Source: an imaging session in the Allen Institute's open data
# Two depths of superficial visual cortex treat the same moving stripes differently

When fast stripes filled the screen in front of this mouse, the excitatory cells near the top of its visual cortex were, taken together, no busier than when the screen was blank. About 100 µm further down, the same stripes tripled the number of active cells. Yet the upper cells were far from blind. Nearly all had a few patterns they preferred, many answered a small patch of stripes vigorously, and they tended to respond sooner than the cells beneath them. Their total changed so little partly because a small group fired on the blank screen and fell quiet just as the others began.

The mouse was also a keen runner. It ran through 83% of the gratings, typically at about 30 cm/s, so this is mainly a portrait of cortex during locomotion. When it rested, its cells lost two thirds of their response to their favourite patterns.

## The circuit and the experiment

Layer 2/3 of primary visual cortex receives the image mainly from layer 4, combines it with signals from neighbouring cortex, and sends the result to higher visual areas. Other work shows that the layer changes gradually with depth. Its lower pyramidal cells receive more input from layer 4, while its upper cells draw more on input from within the layer, gathered over a wider distance (Weiler et al., 2022).

Here the calcium indicator GCaMP6f was expressed in excitatory cells of the Cux2 line, which marks layers 2/3 and 4, in one 16-week-old female. She watched a screen for about 68 minutes with no task. First came ten minutes of small striped patches at 81 positions. Then came 100 full-screen drifting gratings, combining five stripe widths, five drift rates and four directions from one half of the compass. Each was shown 15 times for one second, with 1.25 seconds of grey in between. The stimulus sizes and grey background are assumed, as the record omits them.

Four sites, looking at points spread over about 80 degrees of the visual field, were each imaged at two depths and yielded 820 cells. Of these, 430 "upper" cells lay in three planes at 150 µm and 263 "lower" cells in three planes at 242–250 µm. Another 127 lay in a plane of uncertain depth. The eighth plane, a deep one logged at 232 µm, held only five labelled cells and is left out. Depth alone places the lower cells in deep layer 2/3, near a border with layer 4 that lies at about 300 µm (O'Herron et al., 2020).

A "transient" below is a calcium rise well clear of the noise. It probably marks a burst, since imaging of this kind misses most single spikes (Huang et al., 2021). The logged stimulus times ran a steady second late and are shifted to match, so differences in timing are more trustworthy than absolute delays.

## Upper cells favour slow, coarse stripes, while lower cells cover the whole range

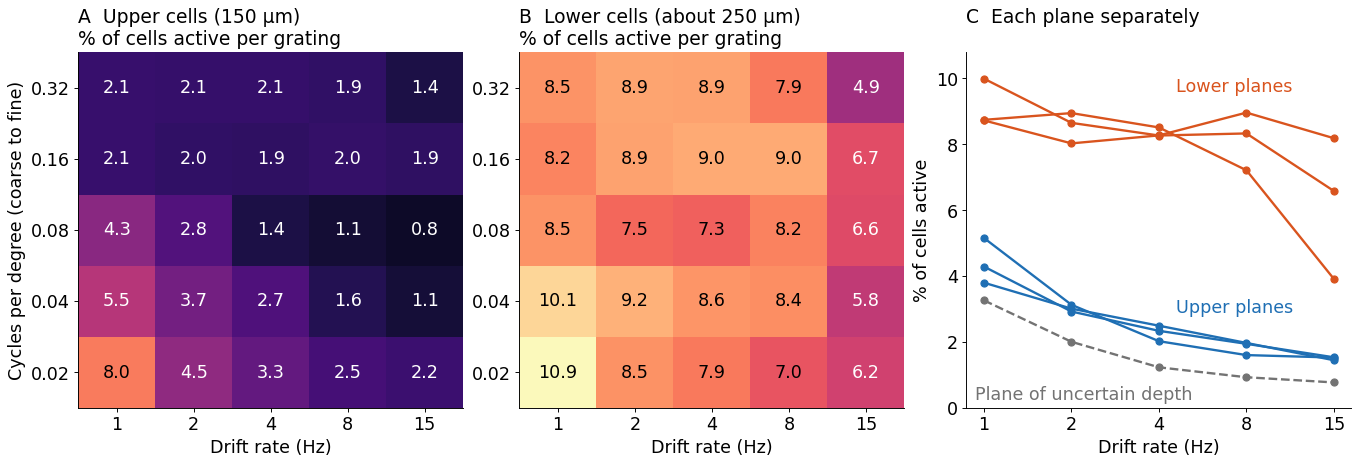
In the grey gaps the two depths were similar: 1.8% of upper cells and 2.3% of lower cells began a transient each second. An average grating raised this to 2.6% above and 8.1% below. The planes agreed closely, with all three upper planes between 2.5% and 2.7% and all three lower planes between 7.5% and 8.4%.

The size of the gap depended on the pattern. The coarsest, slowest grating, with a 50-degree period drifting at one cycle per second, recruited 8% of upper cells and 11% of lower cells. Gratings drifting at 8 or 15 Hz recruited only 1.7% of upper cells but still 7.1% of lower cells. Across stripe widths and drift rates, recruitment varied about tenfold above and only twofold below. The difference held on running trials alone. It also survived complete subtraction of the glow from surrounding axons and dendrites, and noise was similar at the two depths.

Two observations limit the conclusion. Labelled cells were scarcer in the lower planes, so those found there may be an especially active sample. Against an equal number of the most active upper cells, their threefold advantage shrank to just under twofold. Weakly responding cells also had similar drift-rate preferences at both depths, so that difference came mostly from strong responders. Second, the uncertain plane was logged at 232 µm, yet it behaved like an upper plane, with only 1.6% of cells recruited. Its depth record is inconsistent, but it was the shallower member of its pair, imaged by the same one of the microscope's two beams as the upper planes. If that depth is right, depth alone cannot explain the split.

Responses are already known to grow with depth in mouse visual cortex (O'Herron et al., 2020). In this mouse the advantage was largest for fast or fine patterns. One possible explanation is that strong layer 4 input lets almost any grating carry some lower cells over threshold, whereas upper cells depend more on a local network that large patterns inhibit.

## One cell in twelve works when the screen is blank

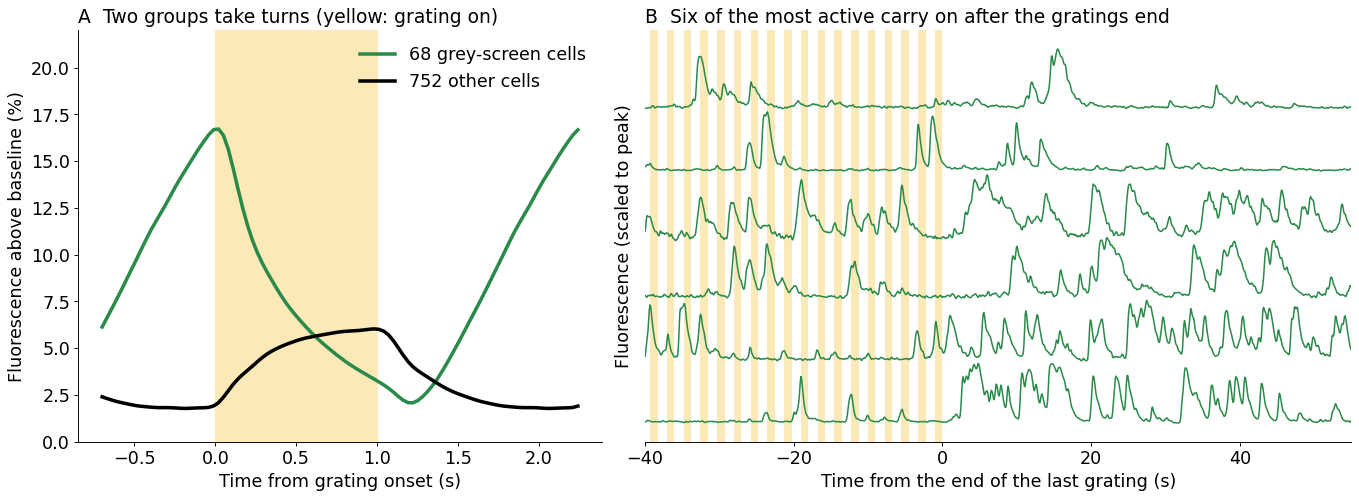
Sixty-eight cells, 8% of the total, were reliably less active during gratings than between them. They produced 6.0 transients per minute in the grey gaps and 0.8 during gratings. The remaining cells did the reverse, going from 0.7 to 2.7. This small group supplied 43% of all transients late in the gaps, and 52% of those in the upper planes. Cells picked on half of the trials took the same share in the other half. They occurred at both depths and were not simply blind to stripes: about two in five had a grating, usually a slow one, that drove them at over twice their grey-screen rate.

The handover helps explain why the upper population looks so indifferent. Without its grey-screen cells, its recruitment rose threefold from the gaps to an average grating and nearly doubled even for fast ones. A steady total was concealing a change in which cells were firing.

The grey-screen cells fell quiet almost as soon as a grating appeared and needed about 0.8 seconds to recover after it ended. They were not simply rebounding from the stimulus. During the final minute, after the last grating, they continued at 5.5 transients per minute, against 1.2 for other cells, though their share fell to about 30%. They did not need running, since at rest they kept about two thirds of their rate. Small patches in their part of the visual field had mixed effects, suppressing about a fifth of them and exciting another fifth.

In other experiments, high-contrast gratings suppress VIP interneurons, which normally restrain the somatostatin interneurons that inhibit pyramidal cells. Layer 2/3 also holds more pyramidal cells that prefer low contrast than deeper layers do (Millman et al., 2020). The grey-screen cells may be pyramidal cells that VIP activity releases when the scene is empty. That is a guess, as interneuron types were not identified here.

## Almost every cell is tuned, and almost every cell is usually quiet

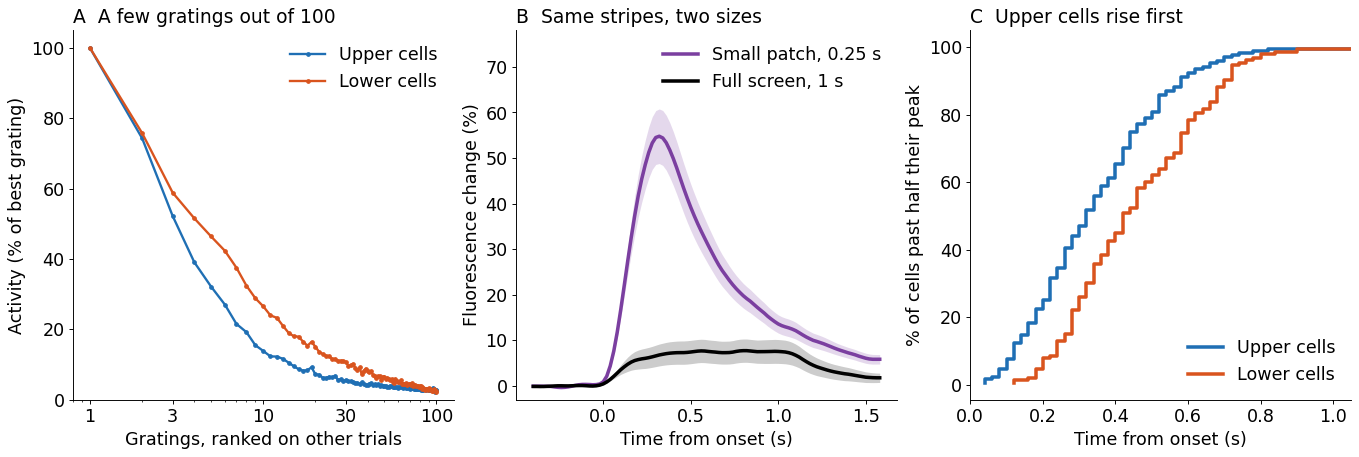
Of the 820 cells, 760, or 93%, distinguished among the gratings better than chance. The figure was 92% after allowing for running speed, and 78% after the harshest correction for surrounding glow. But the typical tuned cell exceeded half its best response for only three of the 100 gratings. On trials not used to rank them, the third-best grating gave 53% of the best response and the fifth-best 35% (panel A). Even the best grating produced a transient on only about a third of its showings in the median cell.

Single events were rare and uneven. The median cell produced 1.3 transients per minute, with the middle 80% of cells ranging from 0.3 to 4.5. A typical transient raised fluorescence by about 50% and lasted 0.6 seconds at half height, while a cell's largest twentieth were at least four times that size. Counting fainter rises would make transients more frequent and smaller. The busiest tenth of the cells produced a third of all transients. An average grating recruited 4% of the population, and none of the 1,500 presentations recruited more than 17%.

Only 29 cells, 3.5%, showed no sign of responding to anything presented. They were noisier than the rest and produced just 0.4 transients per minute, so some may be responsive cells that were poorly seen.

Apparent silence therefore depends heavily on what is shown. With a single conventional setting, 0.04 cycles per degree at 2 Hz, only 18% of tuned cells would have reached half their best response. A plausible mechanism is a high threshold for bursting, crossed only when direction, width and drift rate all suit the cell. The indicator exaggerates this by favouring bursts, so tuning measured in spikes would probably be broader.

## A small patch drives cells about seven times harder than the same stripes full-screen

Half of the cells, 409, had a receptive field that the patches could map. The same stripes, at 0.08 cycles per degree and 4 Hz, also appeared among the full-screen gratings, although the patches came in an unbroken stream and the gratings after pauses. A quarter-second patch in the right place raised these cells' fluorescence by 55% on average. A whole second of the matching full-screen grating raised it by 8% (panel B above). Over an equal early window, the full screen evoked 14% of the activity evoked by the patch, and four cells in five lost more than half their response.

The patches came first, but fatigue is an unlikely explanation, because the last patches and the earliest gratings gave the same 14%. Mapped cells were strongly suppressed at both depths, to 13% above and 16% below. Nor did the effect come from choosing cells that liked patches. With every cell included, a patch at each cell's own best position evoked about seven times the full-screen activity in upper cells and four times in lower cells. A single patch shared by a whole plane, which suits only some of its cells, gave two to eight times in the upper planes and 1.1 to 1.7 times in the lower planes.

This looks like surround suppression, in which stimulation outside a receptive field weakens the response to its centre. Somatostatin interneurons contribute to it by pooling horizontal input from across layer 2/3 (Adesnik et al., 2012). The upper population thus handles moderately fast stripes well when they are local. Its preference for very coarse gratings might arise because a stripe 25 degrees wide resembles a single passing edge more than a repeating texture. Testing that would require patches of several sizes and stripe widths.

## Cells respond in a repeatable order, and upper cells tend to lead

A grating did not start all its cells together. Among 356 cells that responded on at least half the showings of their best grating, the time to half of peak fluorescence ranged from 0.17 to 0.68 seconds across the middle 80%. Cells preferring the same grating kept roughly the same order on separate sets of trials, with a rank correlation of 0.56. Early cells also tended to be early for a second grating, so the order was not just a matter of when a stripe crossed each receptive field. Cells preferring coarse stripes were no earlier than those preferring fine ones.

Lower cells lie nearer the input from layer 4, yet they were the slower group. The median upper cell reached half its peak at 0.32 seconds and the median lower cell at 0.42 seconds (panel C above). Most of that lead remained after allowing for response size and preferred drift rate. It appeared at both sites that had an upper and a lower plane, and shrank to about 30 ms for small patches. The uncertain plane had no lead over its partner, so in this respect it did not resemble the upper planes.

This need not mean that signals travel downward, since a synaptic step takes only a few milliseconds, far less than this imaging can resolve. Calcium accumulates, so a cell that keeps firing reaches half its eventual peak later than one that fires briefly. Upper cells packed 22% of their response into the first quarter second, against 13% for lower cells, and their transients were shorter, 0.50 against 0.66 seconds. But duration is not the whole story, because their fluorescence also began to rise 50–80 ms sooner. One guess is that upper cells fire best in an early opening before inhibition builds, while lower cells gather their drive more slowly. Differences in calcium handling could also contribute.

## At rest, two thirds of the response is gone

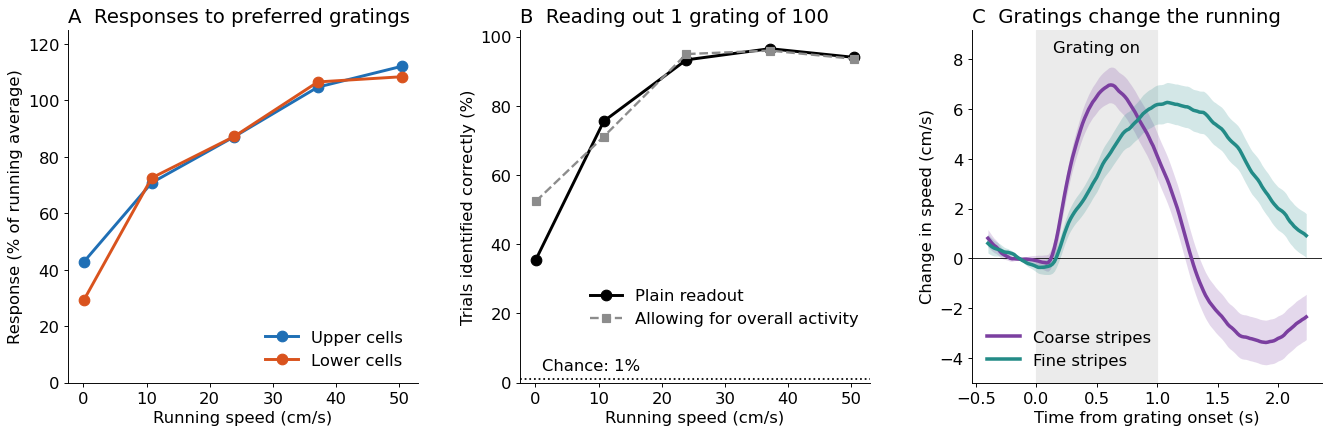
The mouse stood still for 161 gratings. On those trials, well-tuned cells gave only 34% of their running response to their preferred patterns, with a large loss at both depths (panel A). All 16 rests lasting four trials or more showed the drop, leaving between 16% and 42% of the response. They were scattered through the session, which rules out slow drift. Baseline brightness changed by only about 1% in the median cell, arguing against a shift of focus.

Responses followed speed in a graded way, reaching about 70% of the running average at 5–15 cm/s and 110% above 45 cm/s. They also followed it quickly. Brief slowdowns in the middle of a running bout were enough to halve them, and speed during the grating predicted the response better than speed over the preceding ten seconds.

For such a sparse code the cost was large. A linear readout of the population named the exact grating, out of 100, on 94% of held-out running trials and on about a third of resting trials (panel B). The readout had learned mostly from running trials, and compensating for overall activity raised its resting score only to about half.

Locomotion is known to weaken surround suppression (Ayaz et al., 2013), which could make full-screen responses especially dependent on running. But patch responses fell too. They kept about three quarters of their size during a rest in the first minute, and only about 30% during the three later long rests. That looks more like a general loss of gain, with cells near a bursting threshold perhaps turning a modest change of input into a large change of output. The interneuron mechanism is more complex than simple release from inhibition (Dipoppa et al., 2018). Without eye measurements, the effects of locomotion cannot be separated here from those of arousal, pupil size or gaze.

## The gratings also change the running

When the mouse had been running over the preceding seconds, it began to accelerate a little over a tenth of a second after a grating appeared, although nothing rewarded this. Coarse stripes caused a surge of about 7 cm/s followed by braking, leaving the mouse 2.5 cm/s below its starting speed half a second after the grating ended. Fine stripes caused a slower push that left it about 4.5 cm/s faster at the same moment (panel C). Stripes of middle width, the width already seen in the patches, gave the smallest surge.

Stripe width explained only about 3% of the trial-to-trial variation in that later speed, but the effect was well beyond chance and appeared in each third of the grating sequence. The initial surge, averaged over all gratings, held at about 6 cm/s through the first two thirds and fell to 1 cm/s in the last. A resting mouse usually stayed at rest.

The quick start suggests a reflex, perhaps through the midbrain, and the late fading could be habituation or tiredness. This recording can neither locate the pathway nor separate those causes. Even passive viewing may therefore form a weak loop in this animal: the pattern altered the running, and a speed change of this size went with a change of up to about a tenth in the cortical response.

## What this session supports

In one fast-running mouse, the labelled cells at about 250 µm represented a wide range of full-screen patterns with a fairly constant fraction of their number. Cells at 150 µm responded most strongly to small or slow, coarse patterns, and on a blank screen much of their activity came from a small group that most gratings silenced. These are measurements from three planes at each depth, with sparser labelling below. The proposed roles of layer 4 input and of particular interneurons are inferences from other work, and other mice must show whether the split is general.

